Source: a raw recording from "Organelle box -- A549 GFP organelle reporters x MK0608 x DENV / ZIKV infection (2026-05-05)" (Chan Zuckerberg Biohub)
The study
Live human A549 lung adenocarcinoma cells, each well carrying one GFP organelle marker and one mCherry virus reporter, are imaged with or without dengue or Zika virus and with the antiviral MK-0608, which blocks viral genome replication, or its solvent DMSO.

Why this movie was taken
It is one of 16 fields of well C3, uninfected cells with 30 µM MK-0608; the matching uninfected DMSO fields are in well C2. Fields of one well may overlap and are not independent replicates. Top left: GFP-TOMM20 (mitochondrial outer membrane), a maximum projection that may not span the cells' whole depth. Top right: label-free phase, one plane. Bottom left: mCherry pAL40, a dengue infection sensor; from general knowledge, such sensors are anchored in the endoplasmic reticulum and move into the nucleus when cut by the viral protease. Bottom right: merge, GFP green, mCherry magenta. Spinning-disk confocal, 0.353 µm per pixel, gamma 0.7, fixed contrast; the brightest parts can saturate. Only 4 frames, at 0, 6, 12 and 18 h after the first, so cells can move, divide or detach unseen. No bleaching, drift or focus correction was added.

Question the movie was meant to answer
Without virus but with MK-0608, how do the mitochondria, the cells and the sensor signal look, and does any of this change over 18 h?

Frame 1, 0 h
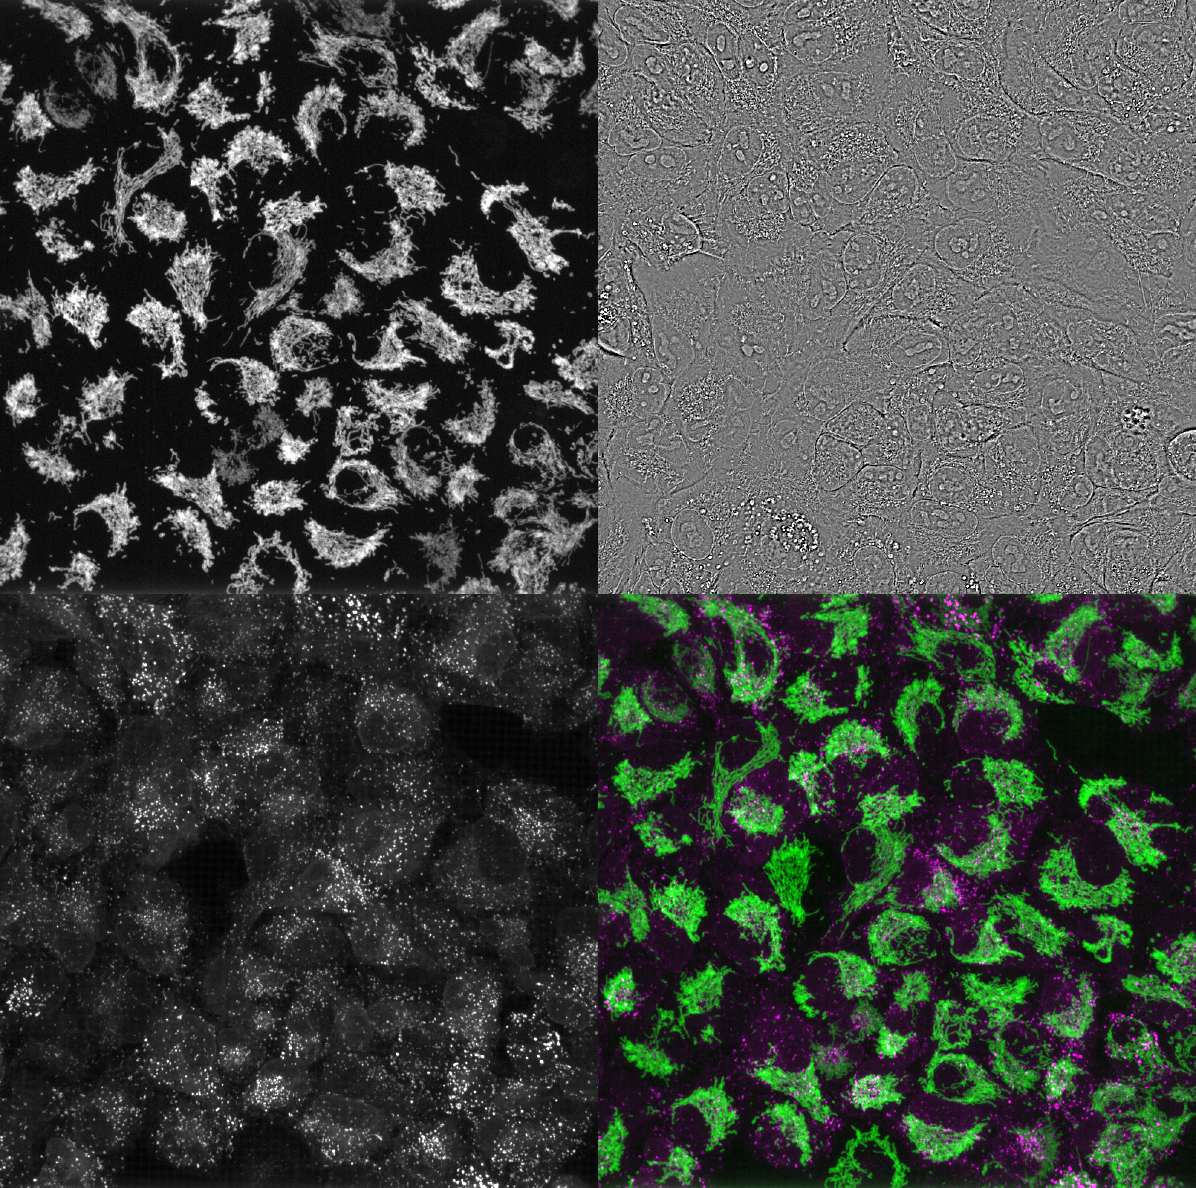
These A549 cells are an uninfected, drug-treated control. TOMM20 sits in the mitochondrial outer membrane as part of the protein-import complex, so its GFP outlines a network that normally fuses, divides and travels along microtubules. The sensor should stay out of the nucleus because no viral protease is present to cut it. MK-0608 is a nucleoside analogue aimed at the viral RNA polymerase. In other work, some related analogues were also used by the mitochondrial RNA polymerase, so the field tests for harm without virus. How long the drug has been present is not stated.

The cells form a nearly confluent, spread layer, with clear nuclei and nucleoli in phase; a few are vacuolated or rounded. Most gather their mitochondria beside the nucleus in dense caps or crescents, with only scattered pieces further out. Many networks are still tubular, and some run in long parallel filaments, so widespread fragmentation is not evident. Marker brightness varies between cells, probably through expression or depth.

The sensor gives a dim cytoplasmic haze plus many puncta, possibly mCherry held in lysosomes, without general nuclear enrichment. One cell with bright mitochondria has almost no sensor, so dark patches need not be empty space.

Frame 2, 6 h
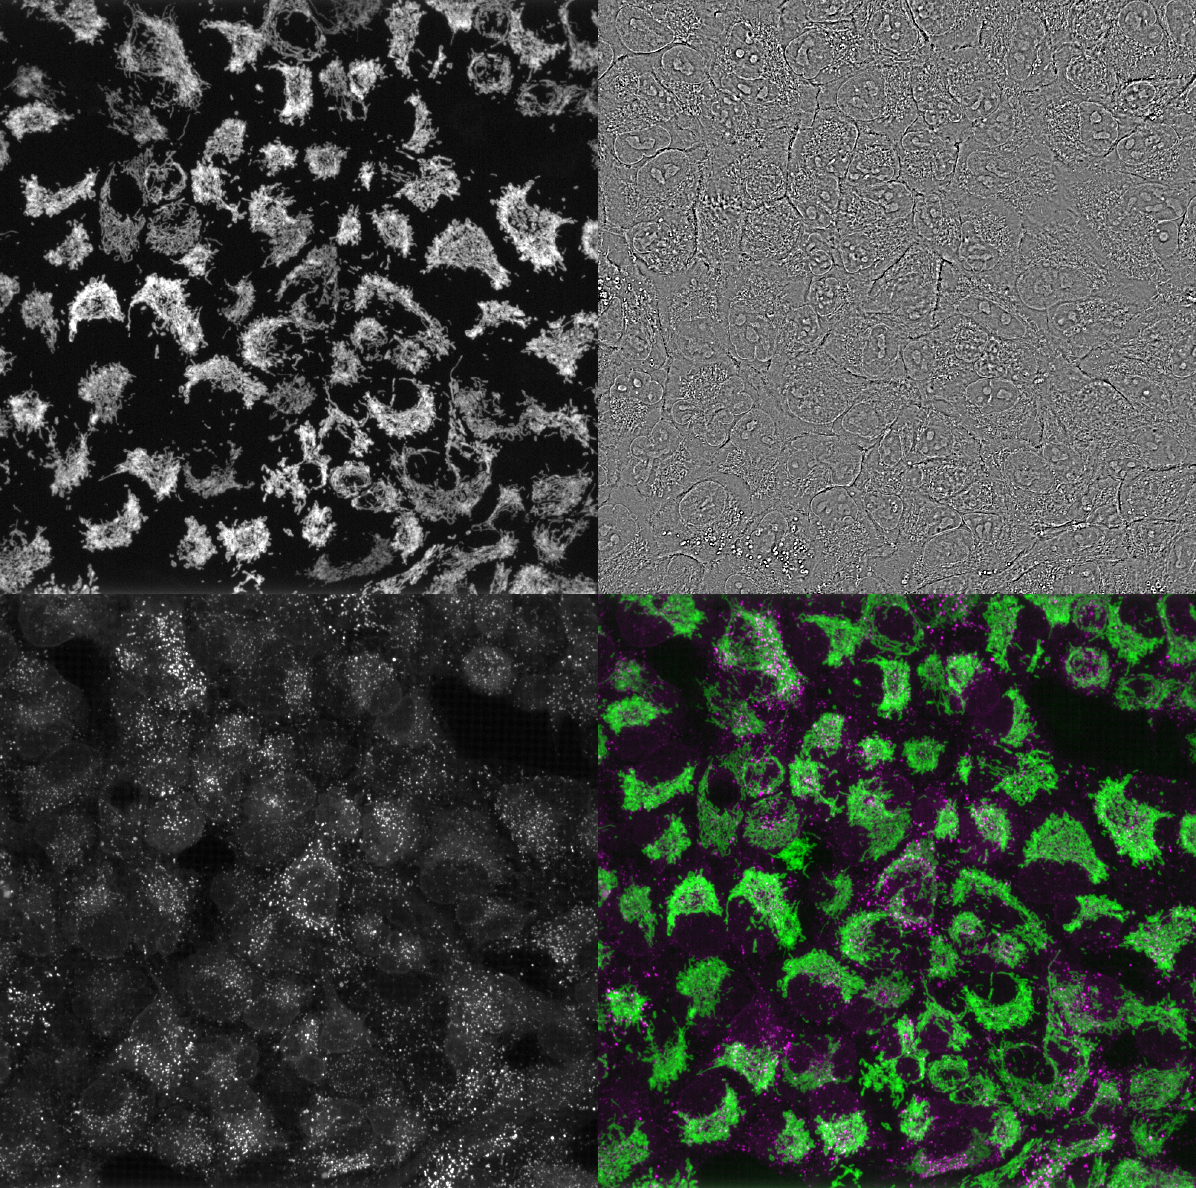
The layer stays alive and attached while its cells rearrange, so many outlines and mitochondrial caps cannot be matched one to one across the six-hour gap. Most mitochondria are still gathered beside the nucleus. Their tubules look somewhat shorter and more curled, and the long parallel bundles are less common, although long filaments persist in several cells. That could mean a modest shift toward mitochondrial division, or cells losing elongated shape and aligned microtubule tracks. The DMSO fields began with more open space and fewer mitochondrial clusters, so even that comparison does not isolate MK-0608.

Division is probably under way, though none was caught: near the bottom, where one cell had a ring of mitochondria around its nucleus, two smaller ring-like networks now lie side by side. The sensor-poor area that held the cell with bright mitochondria has shrunk from about 530 to 160 µm², leaving a small mitochondrial cluster and a second, fainter patch below it. Division of that cell or neighbours spreading over it would fit. No wave of rounding or detachment is evident, and the vesicle-rich cell area near the lower edge persists.

The sensor remains cytoplasmic haze and puncta with no general nuclear enrichment, as expected without viral protease. Its brightest puncta are already about a tenth dimmer while the haze is steady. The large sensor-dark patch persists and holds nuclei in phase but few labelled mitochondria, so its cells probably express little of either marker.

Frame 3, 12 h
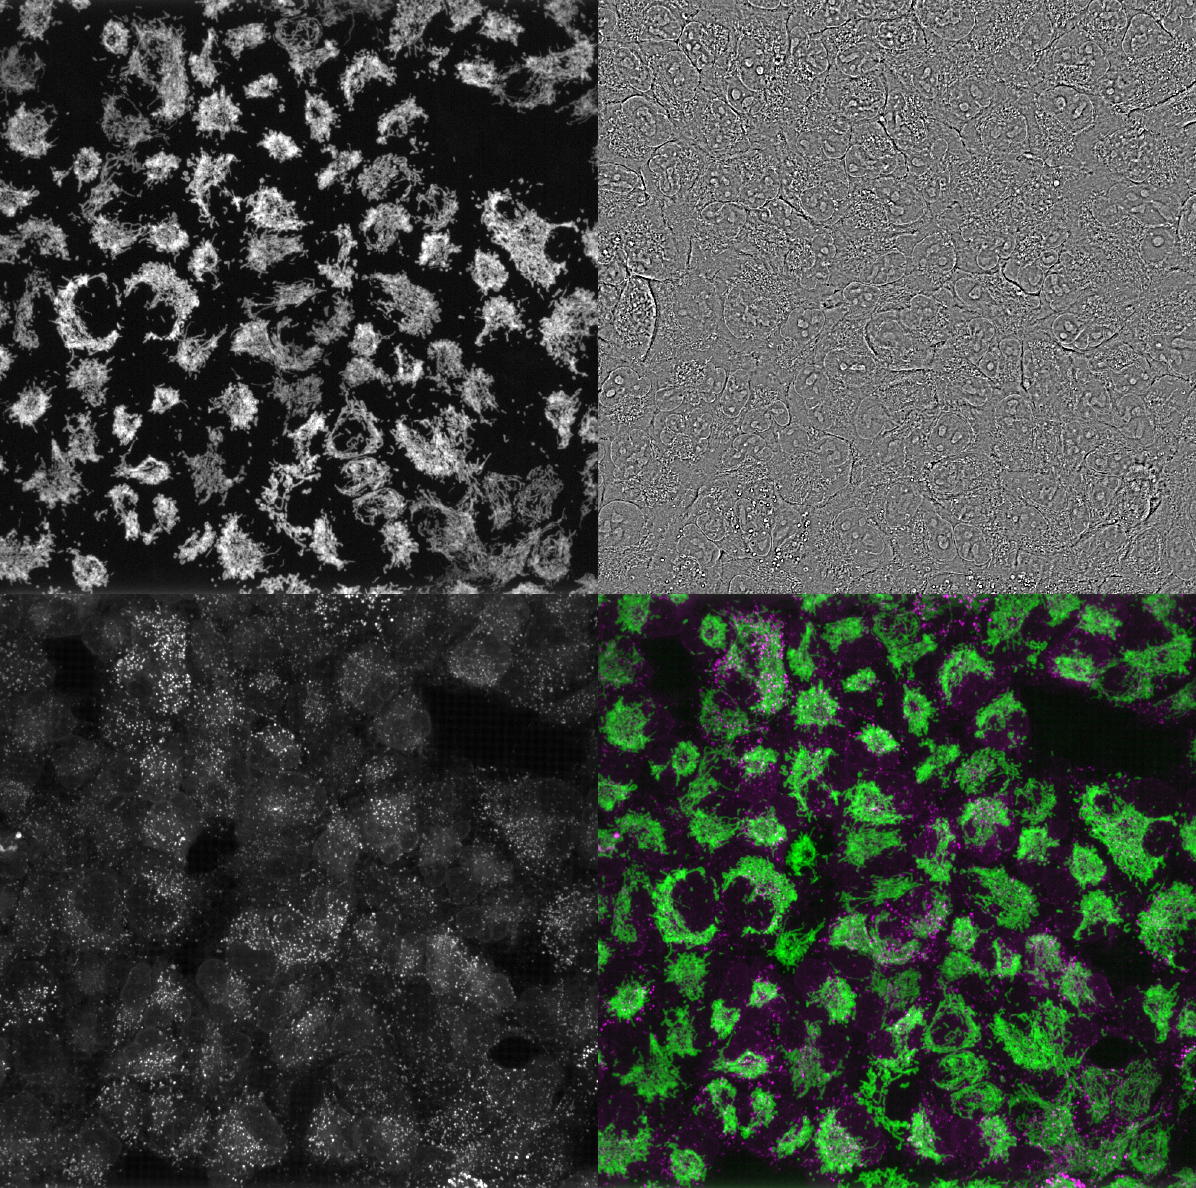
The monolayer keeps rearranging without a collective stress response, and its mitochondria remain mostly tubular and gathered beside the nuclei. Long parallel bundles become rarer still, while fine filaments are resolved in many cells and no general breakdown into fragments is seen. Loss of elongated cell shape could account for this, but a modest change in the balance of fusion and division is not excluded. Two neighbours on the left that probably kept their places have extended their mitochondrial caps into long arcs around the nucleus, showing redistribution rather than loss. Many other networks are small, compact rosettes, possibly from crowding or unseen divisions. Near the bottom, one sensor-poor cell keeps unusually thick, blobby mitochondria, so that appearance is local and long-lived. The paired ring-like networks beside it stay together, as sister cells might.

At the left edge, where a vesicle-rich, refractile cell already lay at 0 h, a cell again has a strongly refractile border and may be rounding up, but the surrounding layer stays attached.

The sensor still shows no general nuclear enrichment. Its brightest puncta are now about a quarter dimmer than at 0 h while the diffuse haze is unchanged, so general bleaching or loss of focus is a less complete explanation than lysosomal turnover or sharing of old puncta between daughters. Uninfected DMSO fields dim similarly, so the drug is not needed for it. The sensor-poor area that began with one bright-mitochondria cell now contains two well-separated mitochondrial clusters, from division or a neighbour's movement.

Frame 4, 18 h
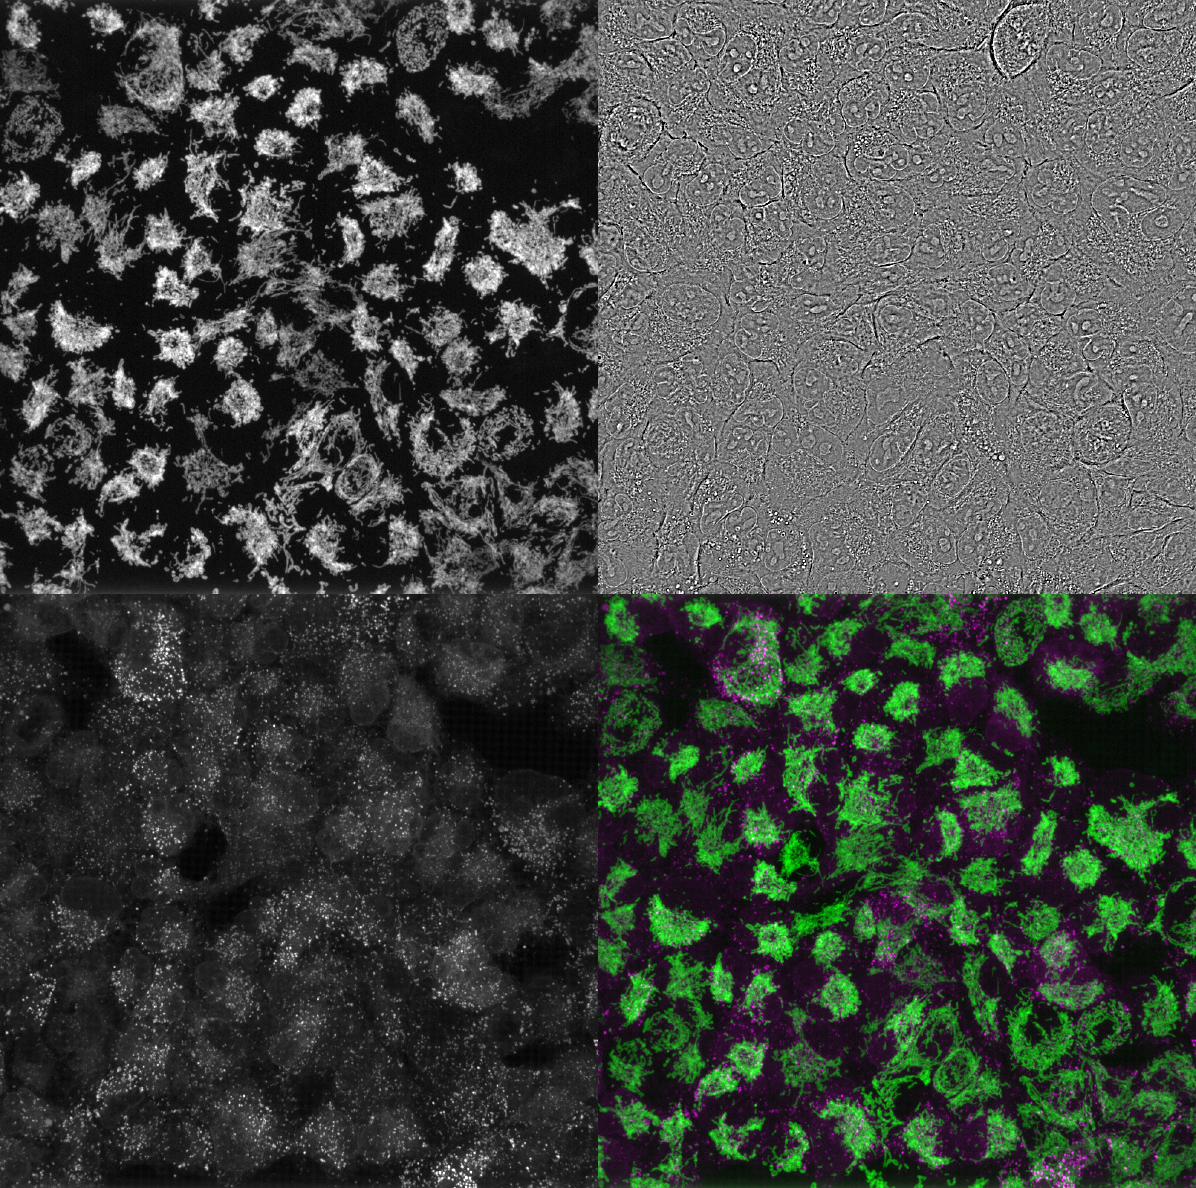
By 18 h cells are visibly dividing in the presence of MK-0608, and the layer is denser. A round cell near the upper left is apparently in anaphase: phase shows two separated, curved chromosome masses with a clear zone between them, and its mitochondria surround two matching empty zones. The new refractile cell near the top has short, rod-like mitochondria dispersed through its body around an off-centre mass resembling condensed chromosomes. A rounded cell at the lower right has condensed, chromosome-like material inside a ring of mitochondria. Both are probably in earlier mitosis. Mitochondria normally fragment in mitosis so that both daughters inherit them (PMC8595210), so these rods need not mean drug stress. A hand count in phase gives roughly 75 nuclei at 0 h and 105 now, consistent with proliferation, though cells can also cross the field edge.

Between dividing cells the mitochondria show no progressive collapse. Some long filaments run through central and lower-right cells, but aligned bundles over the whole field remain about half as common as at 0 h, so the change seen at 6 h has not reversed. Smaller, crowded cells could explain it, and DMSO fields also lose alignment as they fill. The neighbouring arcs on the left are gone; a compact crescent lies beside a large nucleus where one was, consistent with redistribution. A thick, blobby network persists near the bottom.

The refractile cell at the left edge is no longer evident; it may have respread, divided or left. The sensor remains haze and puncta without general nuclear enrichment, with its brightest puncta about 30% dimmer than at 0 h, as in DMSO. The sensor-poor area is now two separate patches, each with its own mitochondria, strengthening the case for division. This field gives no clear sign of progressive mitochondrial toxicity, but TOMM20 shape does not measure respiration or mitochondrial transcription.

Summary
TOMM20 marks the outer membrane of mitochondria, which move along microtubules and fuse or divide as cells change shape. Here, uninfected A549 cells kept a nearly confluent, attached layer for 18 h in MK-0608 and went on dividing: a hand count in phase rose from roughly 75 to 105 nuclei, and at 18 h one cell was apparently in anaphase and two more were probably in earlier mitosis. At 0 h most mitochondria sat beside the nucleus in dense caps, with long parallel filaments in some cells. From 6 h the tubules looked shorter and more curled. By 12 h many networks were compact rosettes, while two neighbours had mitochondria arching around their nuclei; those arcs were gone by 18 h. Some long filaments were present at 18 h, but aligned bundles stayed about half as common as at 0 h, so the overall change was not reversed. Cell shape, division and crowding probably explain most of it. Refractile cells lay at the left and right edges at 0 h, at the left edge again at 12 h and near the top at 18 h, without a wave of rounding. The sensor stayed as haze and puncta, as expected without viral protease; its brightest puncta dimmed from 6 h and were about 30% dimmer by 18 h, while the haze held steady.

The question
The movie shows a living, dividing layer with mostly tubular, perinuclear mitochondria and a sensor without general nuclear enrichment. Three things change over 18 h: cells become more numerous, mitochondrial networks become more compact and less aligned, and sensor puncta dim. Three uninfected DMSO fields show more mitochondrial clusters, less alignment by 18 h and puncta dimmed by a similar 31 to 37%, so none of these trends requires the drug. The comparison is imperfect: the DMSO fields started with more open space and fewer mitochondrial clusters, and traced network pieces shorten more clearly in the drug fields, by a rough measure that did not cleanly recognise the short mitochondria of mitotic cells. A small drug effect on mitochondrial length or on growth rate is therefore not excluded. Each condition is one well. Outer-membrane shape also cannot show respiration or mitochondrial transcription, and six-hour gaps hide most divisions and brief stress.

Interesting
1. A cell with bright mitochondria but almost no sensor at 0 h occupies a sensor-poor patch that shrinks and splits by 6 h, holds two mitochondrial clusters by 12 h and forms two separate patches, each with mitochondria, at 18 h. It probably divided and passed on low sensor expression; moderate confidence, since neighbours could have moved. Frequent imaging with a nuclear label would show lineage.

2. The rounded cell near the top at 18 h has dispersed, rod-like mitochondria, and the anaphase cell's mitochondria surround its two chromosome masses. Mitochondria normally fragment in mitosis (PMC8595210), so local fragmentation here probably marks proliferation rather than toxicity; high confidence in the anaphase, moderate in the other mitoses. A chromatin label imaged every few minutes, with and without MK-0608, would show whether mitosis takes its normal time.

3. Sensor puncta dim while the diffuse haze does not, with and without the drug. If the puncta hold long-lived mCherry in lysosomes, they may be broken down or shared between daughters faster than they are refilled; high confidence in the dimming, low in the cause. A lysosome dye and counts of puncta per tracked cell would test this.

